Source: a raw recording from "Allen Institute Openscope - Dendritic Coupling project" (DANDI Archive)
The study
Awake, head-fixed mice, free to run on a wheel, watch a screen while a dual-beam two-photon mesoscope images two depths of visual cortex at once. The project asks whether coupling between apical dendrites and somata depends on how well visual input matches predictions.

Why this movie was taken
It is one of many recordings, not chosen for its content, from a session with regular sequences and no violations. Female mouse 621603 (Rbp4-Cre;Camk2a-tTA;Ai93, 157 days), posteromedial visual area; GCaMP6f in layer 5 pyramidal neurons brightens as calcium rises with activity. Left: nominal 20 µm, aimed at apical dendrites. Right: nominal 375 µm, aimed at cell bodies. Bright cells may ghost at the same spot in the other panel. Blank screen 0-9.9 s, then 'fixed' Gabor sequences to 44.4 s (four 0.3 s images, 0.3 s blank, every 1.5 s). Running about 0-6 s and 25-42 s, up to about 50 cm/s in 2.2 s means; otherwise near zero. Motion-corrected and denoised by the authors; 3 raw frames (10.7 Hz) averaged, about 0.28 s per frame, so single images are barely resolved. Contrast fixed, set separately per panel, gamma 0.7. Scale not recorded; orientation may be rotated or mirrored. Horizontal bands in both panels are unexplained.

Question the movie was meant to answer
Does activity in either plane change with Gabor onset or running, and do the two planes change together?

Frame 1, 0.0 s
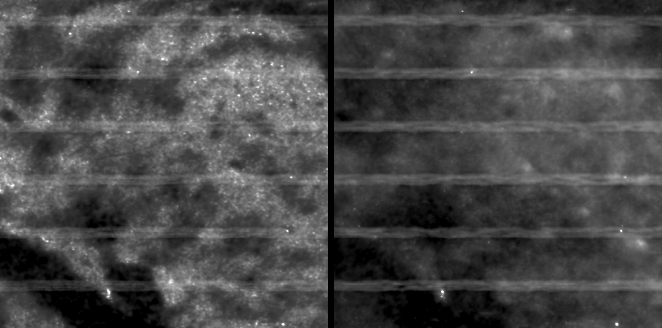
Layer 5 pyramidal neurons have cell bodies deep in the cortex and send apical dendrites up to branch into tufts in layer 1, just under the pia. From other work, the soma mainly gathers local and feedforward input, while the tuft receives much of the long-range feedback that could carry predictions. Dendritic calcium spikes and back-propagating action potentials couple the two compartments, and GCaMP6f reports the calcium that enters during either. Here regular Gabor sequences, with no violations, and bouts of running will test whether tufts and somata change activity, and whether they do so together.

At this moment the mouse is running in front of a blank screen, so any activity reflects behavioural state or ongoing cortical drive. The superficial plane is a dense felt of fine puncta, probably tuft branches and spines cut in cross-section, interrupted by dark branching gaps that are probably surface blood vessels. The deep plane is diffuse, with only a few soft patches that may be somata, and no cell body stands out as strongly active. The bright paired spot at the edge of a dark gap sits at the same place in both planes, so it is probably crosstalk rather than coupled activity. One frame cannot separate resting fluorescence from calcium transients.

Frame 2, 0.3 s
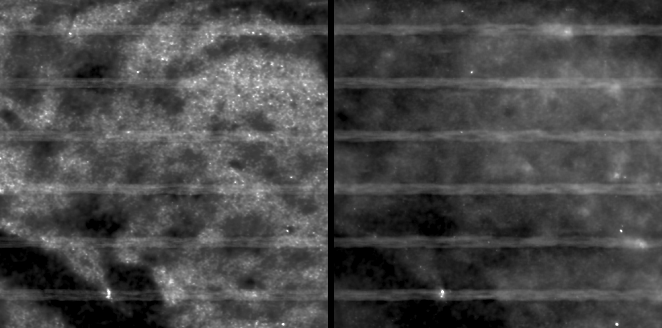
The layer 5 population shows no collective calcium event over this interval, although the mouse is still running, but one small deep element toward the lateral edge is beginning to brighten. It roughly doubles its signal by 0.3 s with no band over it, so it is probably a soma or dendrite starting a brief burst. The superficial puncta keep their places and nearly the same brightness, and the other soft patches in the deep plane, possibly somata, stay dim and diffuse. In other work, GCaMP6f rises within roughly 100 ms of a spike burst and takes a few hundred ms to fade, so strong, synchronous firing should have shown here. Sparse spikes would not: under typical population imaging, single spikes are often detected less than 10% of the time [PMC8060029]. Running alone is therefore not producing an obvious population-wide response at this moment, though a steady running-related elevation would look the same without a stationary baseline.

The horizontal bands shift together in both planes while the tissue stays put, so patches they cross, including the paired spot, can seem brighter without any calcium rise or any coupling between dendrites and somata.

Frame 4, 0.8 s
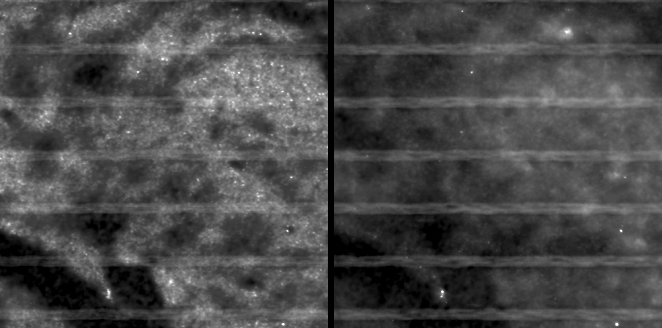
Two layer 5 elements in the deep plane have probably fired short bursts of spikes, slightly out of step, while most of their neighbours stay quiet. Near the upper edge of that plane, a soft patch brightens into a compact spot with a faint halo and holds that brightness over two successive frames. A smaller element toward the lateral edge, already rising at 0.3 s, peaks at 0.6 s and has lost about half its signal by 0.8 s. No band covers either one at its brightest; calcium entering a soma or thick dendrite through voltage-gated channels is the likelier cause, though a small axial shift during running remains possible. Their different timing argues against one shared shift.

The superficial plane shows no matching spot at either position, which argues against crosstalk. It does not show that these cells' tufts are silent, because their branches may lie elsewhere or be lost among the puncta. With the screen blank, running-related or spontaneous input could drive the cells. A third patch, near the opposite edge, has been fading since the start, probably through calcium clearance, and a departing band exaggerates its drop. The tufts show no collective change.

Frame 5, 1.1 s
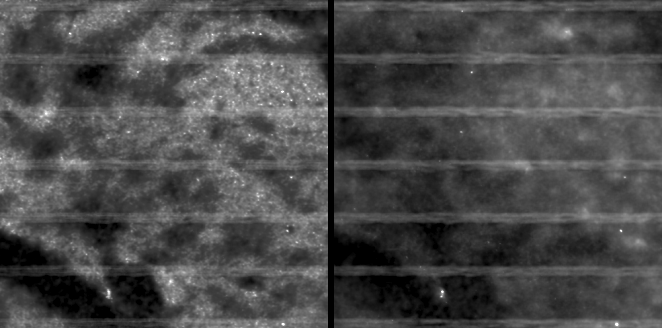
The layer 5 neuron that lit up in the deep plane is now losing its calcium signal, which fits a short burst that has ended rather than sustained firing. Its compact centre dims clearly within about 0.3 s, leaving a soft, fainter patch, and no band covers it in either frame. Pumps and exchangers probably are clearing calcium while GCaMP6f releases it; in other work this fade takes a few hundred ms. The quick rise and fall strengthens the burst reading, though running could also have moved the cell briefly through focus.

A second soft patch, toward the opposite edge, looks slightly brighter while clear of the bands, but the gain is too small to call a response. The tufts show no matching rise or fall; one clump that brightens lies under a shifted band. Running continues, so it is not holding this cell at its peak or recruiting the population together.

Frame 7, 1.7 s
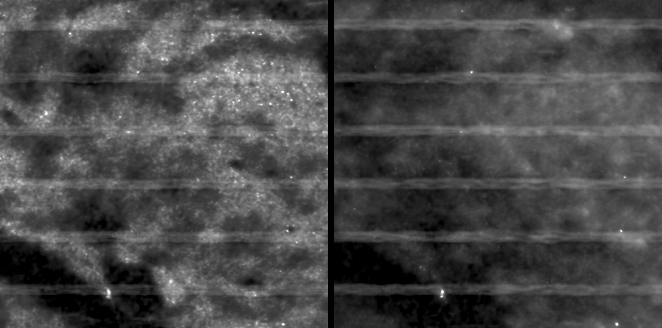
The layer 5 population stays mostly quiet as the mouse keeps running, with no new burst that stands out in either plane. The neuron that lit up earlier remains a soft, dim patch at 1.4 s, which continues the fading of its calcium signal. By 1.7 s a band crosses it, so its apparent regain is not evidence of renewed spiking. The patch toward the opposite edge dims at 1.4 s and is then covered too, so its earlier slight gain now looks like flicker rather than a response.

The tufts keep their pattern of puncta without a shared rise, so one cell's brief event is not part of a wave visible across both compartments. The dark corner in the deep plane lies at the same place as the superficial vessel gap; blood there probably absorbs light and shadows the tissue below, although crosstalk could contribute. Low fluorescence in that corner therefore cannot be read as silent neurons.

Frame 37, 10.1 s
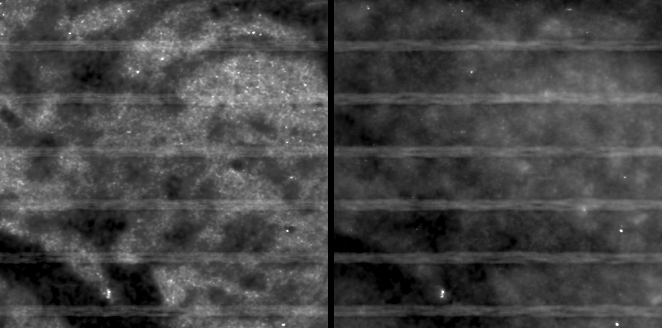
A tuft branch and a deep layer 5 element have each had a calcium transient since the last note, at different times, and the first Gabor has only just appeared. In the superficial plane a thin branch and several puncta in line with it brighten at about 4.7 s, peak at 5.0 s and fade by about 5.6 s, as the run winds down. The shape and shared timing fit calcium entering one dendrite, by back-propagating spikes or a local dendritic spike. At about 7.5 s, with the mouse at rest and the screen blank, a compact element in a corner of the deep plane flares clear of bands and fades over about 1 s. It is probably a soma or thick dendrite firing a spontaneous burst, since neither running nor an image accompanies it. No deep partner matches the tuft event beyond a faint, diffuse patch that brightens with it.

As running ends, the element near the upper edge loses the modest signal it had held through the run, and both planes dim by about 5%. Lower running-related activity fits, but a small axial shift of the brain could do the same. The gaps between puncta keep their contrast overall.

From 9.8 to 10.1 s neither compartment responds collectively to the Gabor, though this frame is too early to exclude a response. Two compact deep patches, visible before the image, are not responses to it.

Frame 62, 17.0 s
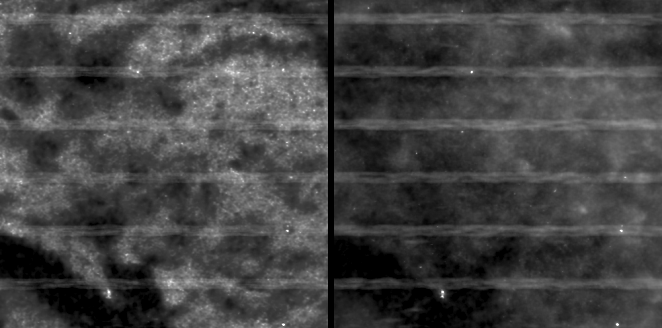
Layer 5 dendrites and deep elements are firing separate, brief calcium events while the mouse sits nearly still. A deep element near the lateral edge brightens at 10.6 s, stays bright at 10.9 s and is fading by 11.2 s, during the first Gabor sequence. It is the first candidate for a visual response, but one coincidence cannot separate that from spontaneous firing. In the superficial plane a thin, curved tuft branch emerges by about 12.8 s, peaks at 13.4 s and sinks back to a faint line by about 14.5 s. Calcium rises along its visible length together, which fits a dendritic spike or back-propagating spikes entering that branch. No deep element brightens clearly at the same time; its soma may lie outside the field or out of focus.

A patch near the upper edge of the deep plane then rises at 15.9 s, peaks at 16.2 s clear of bands, and fades to a soft remnant by 17.0 s. With no running, brain movement is a less likely cause than a burst of spikes. It lies where a cell lit up during the first run, so running is not required to drive it. A Gabor sequence begins near 15.9 s, but other sequences pass without a response here. The tuft branch and the deep elements are active seconds apart, so coupling between the planes is not visible.

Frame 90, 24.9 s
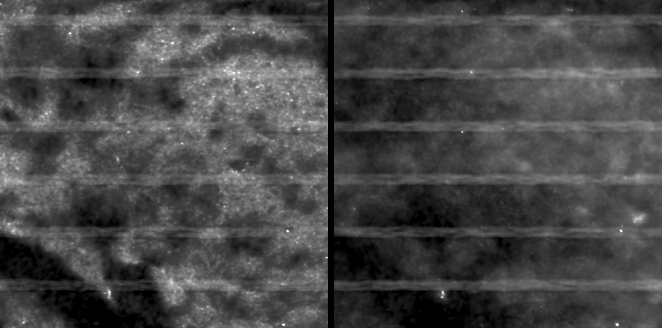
Three layer 5 elements in the deep plane, probably somata or thick dendrites, are firing bursts at different times while the mouse is at rest. The strongest, near the lateral edge, starts to rise at 20.4 s, is brightest at 20.7-20.9 s clear of bands, and fades by 21.5 s. It lies where an element lit up during the first Gabor sequence, so it is probably the same cell. A second element nearby is mildly active around 20 s, then bursts again with a peak at 23.2 s and fades to a soft patch by 23.7 s. A third, smaller one peaks at about 22.1 s. The first brightens once more, less strongly, at 24.6-24.9 s. These separate rises and decays fit calcium entry and clearance in individual cells, and argue against one shared focus shift.

No consistent place in the Gabor sequence links them. The strongest burst starts about when a sequence does, the 23.2 s burst comes late in one, and the 24.6 s rise falls near the end of another. Spontaneous firing is therefore as likely as a visual response, and arousal before the run could contribute to the last rise. At 24.9 s a new sequence is only starting, so it cannot explain that rise.

The tufts show no matching branch, so coupling is again not visible, though these cells' tuft branches cannot be identified.

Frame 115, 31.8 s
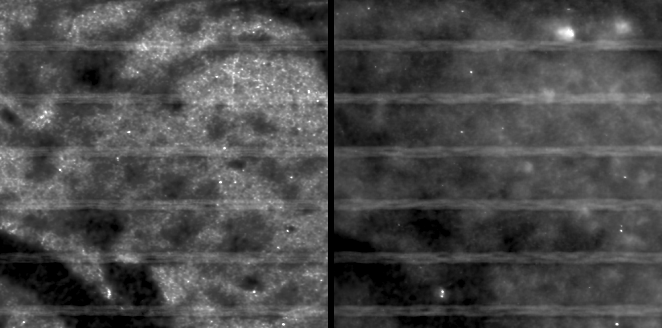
Running has resumed, and both compartments of the layer 5 network become much more active, recruiting elements one after another. In the deep plane one element peaks at 26.0 s, then a spot near the upper edge at 26.3-26.5 s. Its immediate neighbour, the element active in the first run, rises from about 27 s and stays bright, and a second strong element along that edge rises from about 27.4 s. This staggered order fits separate cells firing rather than a single jump in focus.

Tuft branches light up in the same seconds. One, broken by a dark gap, emerges by 26.3 s, is brightest at 27.9-29.0 s and follows the second strong deep element closely. Another, at the site of the 5.0 s event, flares at 29.3-29.9 s with side branches and fades after 30.2 s; a faint deep patch brightens with it at 29.9 s, as it did at 5.0 s. A short third branch and a small deep element both peak at 29.3 s. None of these pairs shares a shape or position, so they are not simply crosstalk.

They are the best candidates for coupling so far, through back-propagating or dendritic spikes, but no connection is visible and shared running drive would also align them. Bright points across the tuft layer rise several-fold over rest; running can shift focus, so not all of that need be calcium. By 31.8 s the branches have largely faded, the second strong element has dimmed and its neighbour stays bright. The Gabor onset near 30.9 s brings no obvious new rise.

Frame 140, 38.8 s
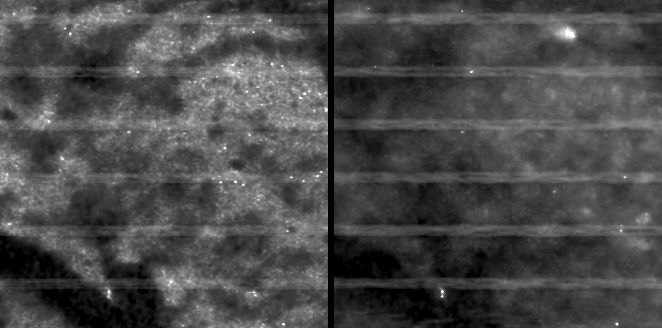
Layer 5 elements in both planes are firing at different times during the run. The deep element near the upper edge stays strongly active, surging near 32.4 and 35.5 s, falls to about half by 37.7 s, then brightens again from 38.5 s, clear of bands. This suggests renewed bursting rather than unbroken firing. Three other deep elements each have one brief event: one in a corner at 32.7 s, one in another corner at 35.2 s, and one near the lateral edge that is bright at 37.1 s, peaks at 37.4 s and is a faint patch by 38.0 s. A weaker patch beside the last one emerges at 38.5 s.

The tufts take part too. Two short superficial segments brighten at 32.4 s, during the first surge, and another peaks at 34.9 s, just before the corner element at 35.2 s. The segments differ in place and shape from the deep elements, so crosstalk is unlikely, but with so many events some will coincide by chance. From 38.5 s a scattered group of tuft puncta starts to brighten together, perhaps spines or cross-sections of the same dendrites.

A Gabor sequence starts near 38.4 s, almost too late to drive the rises at 38.5 s after cortical delay and the GCaMP6f rise; chance or running-related drive is equally possible. The second strong element of the previous interval has nearly gone quiet.

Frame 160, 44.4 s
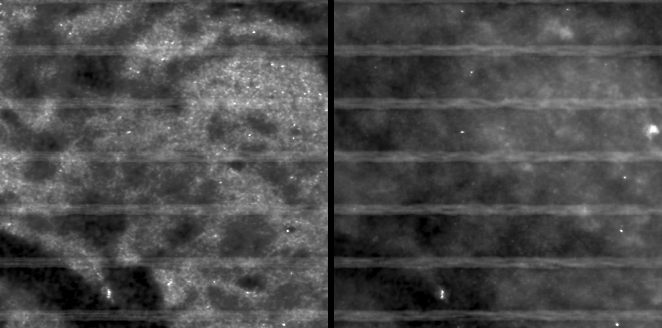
Activity in both layer 5 compartments subsides as the run ends, though a few elements still fire. A group of tuft puncta scattered across one side of the superficial plane has stayed bright from about 39 s, at several sites with nearly the same time course, and fades after about 42.7 s. Spines or cross-sections of a few active dendrites fit, but brain displacement during running could also hold them in focus. In the deep plane the element near the upper edge declines over the same seconds to a soft patch, so the two planes quieten together.

Against this fall, single deep elements, probably somata or thick dendrites, fire at their own times. One near the lateral edge, where the 20.7 s burst occurred, is bright at 41.9 s and fading by 42.2 s. Two others close together on that edge follow: one is bright at 42.7 s, faint at 43.0 s and gone by 43.3 s, although a band over it at first exaggerates the drop; its neighbour is not distinct at 44.1 s, then becomes the brightest element at 44.4 s, clear of bands. Fixed landmarks hold their places, so rapid calcium entry is likelier than lateral drift into view. A sequence is only starting near 44.4 s, so its onset cannot have driven that rise.

The contrast of the dark gaps does not change clearly as running stops. Individual events remain sparse and asynchronous, with no consistent link to Gabor onset, while overall activity follows running more closely.

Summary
Layer 5 pyramidal neurons integrate local input near the soma and, from other work, long-range feedback in their apical tufts, with spikes coupling the two. Here GCaMP6f shows sparse, brief events in both compartments, on a slower rise and fall that follows running. Deep elements, probably somata or thick dendrites, fire singly at rest, for example at 7.5, 10.9, 16.2, 20.7 and 23.2 s. Tuft branches also light up: one at 5.0 s as the first run ends, one at 13.4 s at rest, and several from 26 to 31 s during the second run, when neighbouring deep elements are recruited in turn.

One deep element near the upper edge follows both runs. It is modestly bright until about 5 s, low at rest except near 16 s, strongly active from about 27 s, and a soft patch again by 44.4 s.

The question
Partly answered. Running: yes, as an association. In 2.2 s means, fluorescence of the brighter tissue tracks running speed in both planes (correlation about 0.86 superficial, 0.76 deep). It drops about 5% after the first run and rises about 10% from late rest into the second. Bright points in the tuft layer rise from about 10-30 per frame at rest to 65-75 early in that run; two recordings of the same mouse sitting still show no such sustained rise. Dark vessel areas do not follow speed, so this is not a uniform offset. Running can also move tissue axially by several micrometres, which changes the brightness of small structures [PMC7318612], so the share due to calcium is uncertain.

Gabor onset: no consistent response. At rest neither plane's mean varies detectably through the sequence, and the element that fires at 10.9, 20.7, 24.6 and 41.9 s does so at different phases.

The two planes do rise and fall together with running. Individual matches are only candidates: one tuft branch follows a deep element around 28 s, and another is active with a faint deep patch at both 5.0 and 29-30 s. No connection is visible. In V1, locomotion and visual stimulation raised layer 5 activity without changing soma-tuft coupling, and many somatic events did not reach the tuft [PMC6974354].

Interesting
First, the same tuft branch and the same faint deep patch brighten together twice, once in each run. They could belong to one neuron. Confidence is low: there are two events, the patch was found by searching the whole plane, and shared running drive or focus would also align them. Test: record longer and trace the branch through a z-stack.

Second, the running-linked deep element is far brighter during the second run, with Gabors, than during the first, on a blank screen. Running may amplify its visual input, but speed was higher and arousal and focus may differ. Its signal reaches the display limit, so the size and rhythm of its surges near 29, 32.5 and 35.5 s are unreliable. Test: matched-speed runs with and without Gabors, from unclipped data with axial-motion correction.

Third, scattered tuft puncta brighten together from about 38.5 s and fade after 42.7 s, as running stops. They may be one or a few dendrites active with running, or structures moved into focus. Confidence is moderate that they change together, low on the cause. Test: add a structural marker or vessel dye to measure axial position.

